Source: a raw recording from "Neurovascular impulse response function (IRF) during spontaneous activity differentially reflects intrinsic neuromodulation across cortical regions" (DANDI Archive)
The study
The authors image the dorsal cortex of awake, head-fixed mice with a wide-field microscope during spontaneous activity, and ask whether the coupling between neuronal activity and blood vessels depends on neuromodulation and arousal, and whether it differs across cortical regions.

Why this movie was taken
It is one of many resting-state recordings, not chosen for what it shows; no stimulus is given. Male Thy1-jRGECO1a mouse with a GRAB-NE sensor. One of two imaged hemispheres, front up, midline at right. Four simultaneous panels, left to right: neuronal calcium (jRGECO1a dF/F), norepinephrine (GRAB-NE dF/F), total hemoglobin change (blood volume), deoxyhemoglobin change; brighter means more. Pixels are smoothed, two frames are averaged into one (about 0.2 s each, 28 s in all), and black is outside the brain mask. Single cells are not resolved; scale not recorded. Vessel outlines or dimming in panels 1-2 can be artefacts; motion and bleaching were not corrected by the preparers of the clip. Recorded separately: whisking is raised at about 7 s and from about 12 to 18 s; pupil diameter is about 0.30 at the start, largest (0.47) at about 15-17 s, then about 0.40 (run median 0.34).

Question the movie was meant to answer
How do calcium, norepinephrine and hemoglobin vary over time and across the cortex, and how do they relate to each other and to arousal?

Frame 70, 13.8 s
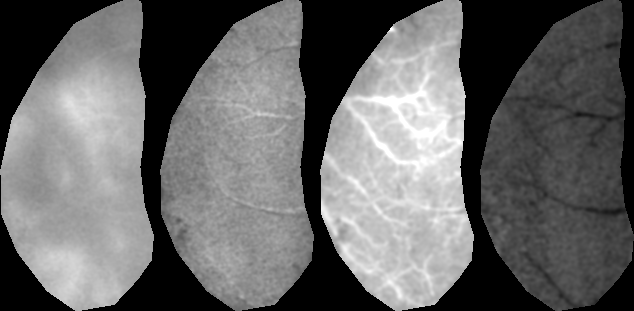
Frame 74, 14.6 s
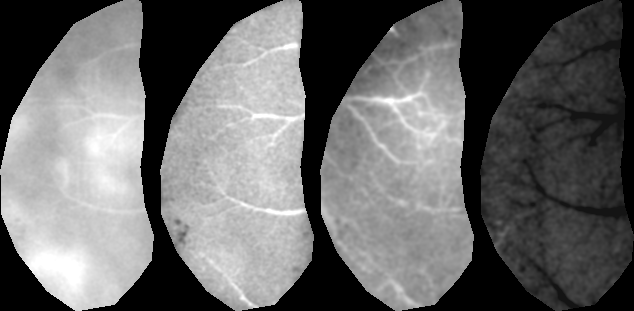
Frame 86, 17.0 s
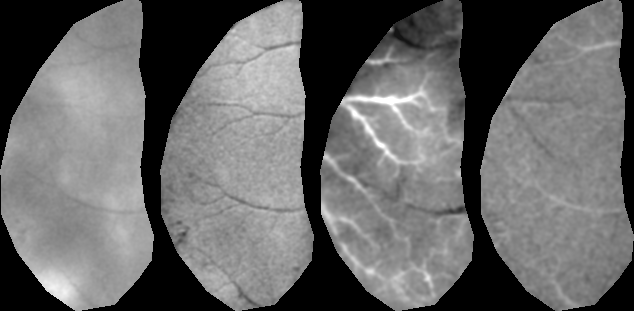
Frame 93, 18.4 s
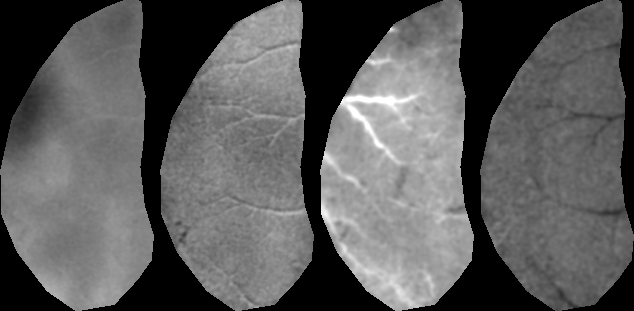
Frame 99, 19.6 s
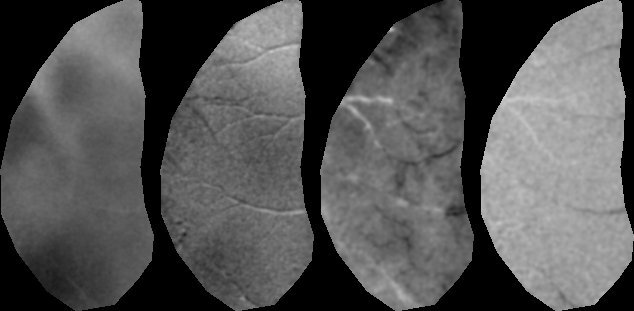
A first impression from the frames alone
The same filled arterial trunks switch from low to high deoxyhemoglobin before the veins do. Seen: at 16.8 to 17.6 s the trunks are full in total hemoglobin and low in deoxyhemoglobin while the posterior vein is slightly high. At 19.6 to 20.0 s the trunks are still above baseline in volume but high in deoxyhemoglobin, while the posterior vein is still low or neutral. The veins turn high by 20.8 s. Because volume has the same sign in both states, a fixed leak of volume into the deoxyhemoglobin estimate cannot produce both signs. Inference: arterial oxygen may rise around whisking and dip after it, then travel through to the veins. Breathing changes are known to alter pial arterial oxygen in awake mice. A bright line beside the dark trunk at 16.8 to 17.0 s suggests that movement may contribute to the first state.

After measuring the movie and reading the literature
Oxygen-poor blood may pass from arteries to veins
In one awake mouse, shortly after a bout of whisking, the deoxyhemoglobin signal rose in brain-surface arteries about 0.4 s before it peaked in the tissue and 0.8 s before the veins, as if oxygen-poor blood had arrived and washed through, but breathing and arterial oxygen were not recorded.

Breathing and arterial oxygen were not recorded in these files, and the movie was not registered. The sequence below is seen; its cause is inferred.

Both trunk states that the first reader described are in the pixels. Late in a whisking bout, at 16.8-17.4 s, the dilated arterial trunks have deoxyhemoglobin (HbR) 0.68 uM below the flanking tissue. At 19.6-20.0 s they are still slightly fuller than the flanks but their HbR is 0.66-0.94 uM above, while the posterior vein is low or neutral. Shifted masks give 0.05 uM noise. The trunk then peaks at 20.0 s, tissue at 20.4 s and the vein at 20.8 s.

The order holds in 4 of 7 HbR rises in this movie, 7 of 9 in a second recording of this mouse and 7 of 13 in mouse 301. It is not convincing in the other three movies: 5 of 11, 4 of 8 and 2 of 8. That is 29 of 56 rises, against roughly a quarter expected from random peaks (my estimate), and two mice, so I do not claim it generally.

The two states need different explanations. The early dark trunk tracks its own dilation; a volume leak of -0.23 returns it to its pre-whisking level, and masking of tissue by a swollen artery would look the same. Higher arterial oxygen during whisking is therefore not shown. The late bright trunk cannot be a fixed leak: it is positive with trunk volume above the flank at 20.0 s and below it at 22.0 s. Simulated leaks do not reproduce the lead in the main trunks (r 0.53 against 0.71), though the margin shrinks with automatic masks. Future tissue HbR predicts the trunk under one volume model but not under the simplest one. At 17.0 s the vein was high without the trunk, so other sources of HbR exist.

Could processing have made it? The lags are one to three 0.2 s frames. Averaging two frames and spatial smoothing blur lags but should not order vessels (inference). Scatter mixes trunk and tissue: raw signals show no lag, and flank subtraction may enlarge the lead. The authors' baseline processing and path lengths could not be checked. The clip is 28 s of a longer run, chosen for pupil variation.

The likeliest reading is a brief fall in incoming oxygen saturation (about 60%), with slower flow the main rival. Arterial oxygen following breathing in awake mice is published (PMC6893036), as are spontaneous desaturations in mice (PMC12424765). What may be new is the artery-tissue-vein sequence in wide-field HbR; the source paper could not be read.

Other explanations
1. Fixed leak of volume into HbR: early state about 65% (b about -0.23, R2 0.47). Late state under 5%: it would need about +1.5 at 20.0 s and -2 at 22.0 s (from a check values). The leak simulation does match 16124024 (0.50 against observed 0.43).
2. Dilated artery displacing or masking lower-saturation tissue: explains the early state as well as rival 1 and cannot be separated from it here. Does not predict a positive excess while the trunk is above flank volume.
3. Slower flow or constriction after whisking deoxygenating blood within the cortex: HbT falls as HbR rises (r -0.65), and trunk HbT is falling at 19-20 s. It predicts tissue and veins first or together, not trunks first, but may drive part of the tissue and vein rise, and fits 16124024, where tissue HbR rises about 5 uM with almost no arterial excess. About 25% as main cause of the late state.
4. Motion: the suspected edge is a vein and the late profile is centred. Trunk signal correlates with antisymmetric weights (HbR r 0.36, NE r -0.45), which the adjacent vein could also give; unregistered. About 7%.
5. Illumination drift: could move the whole field, not arteries and veins in turn. About 2%.
6. Lead exaggerated by subtracting a lagging flank: possible for the size of the lag. Raw trunk and flank correlate best at zero lag (r 0.99), so true transit time is unknown.

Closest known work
PMC6893036 (passages opened): nearest. In awake head-fixed mice, pial arterial PO2 followed spontaneous respiration-rate transients, and locomotion raised spectroscopic oxygenation in parenchyma, arterial and venous blood. Same: arterial oxygen varies over seconds and alters the cortex. Different: PO2 measured directly with respiration recorded; the passages read show no artery-tissue-vein sequence in wide-field HbR and no fall after whisking. Left as new: only that sequence, in 2 mice, as a possible HbR component in wide-field data.
PMC12424765 (passages opened): mice in room air show about 7 peripheral desaturations (3% or more) per minute, most not preceded by apnea. Different: pulse oximetry, no brain.
PMC8282088 (passages opened): cortical tissue oxygen fluctuates in awake mice, with a 0.1-0.3 Hz component. No vessel order in what I read.
PMC11931294 (passages opened): artery, vein and parenchyma hemoglobin in locomotion, mainly total hemoglobin.
PMC10213962, PMC6756514, PMC10406263, PMC11079274 (not opened; openings seen): human MRI with deoxyhemoglobin, induced or spontaneous, as a perfusion tracer. Same principle, other species and method.

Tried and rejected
- Whole-field lag map: dominated by veins (78% lag tissue, 10% lead); its red traces are chosen by lag and circular, so not used. An earlier version crashed.
- Automatic artery mask put the main trunk of 16123997 in the vein class; replaced by transferring the main mask (registration r 0.86).
- 16124037: 2 of 9 artery segments gave -0.2 s; cause unknown, perhaps misclassified.
- 16124003: lead 0.2 s (r 0.89) but trunk HbR follows volume (r -0.74); order in 5 of 11. Not counted.
- 16124024: arterial excess -0.13 to +0.16 uM; signal SD 0.04 against mask noise 0.05; leak simulation does as well.
- 16124027: r 0.28 at -0.4 s; order in 2 of 8.
- Extra arterial oxygen during whisking: not needed given a linear leak.
- In 16123997 many arterial peaks are 0.13-0.18 uM against mask noise 0.08, so single-event order there is weaker than 7 of 9 suggests.
- The 22-term volume model overfits (0.67 fitted in a check, 0.17 cross-validated) and is not used for or against.

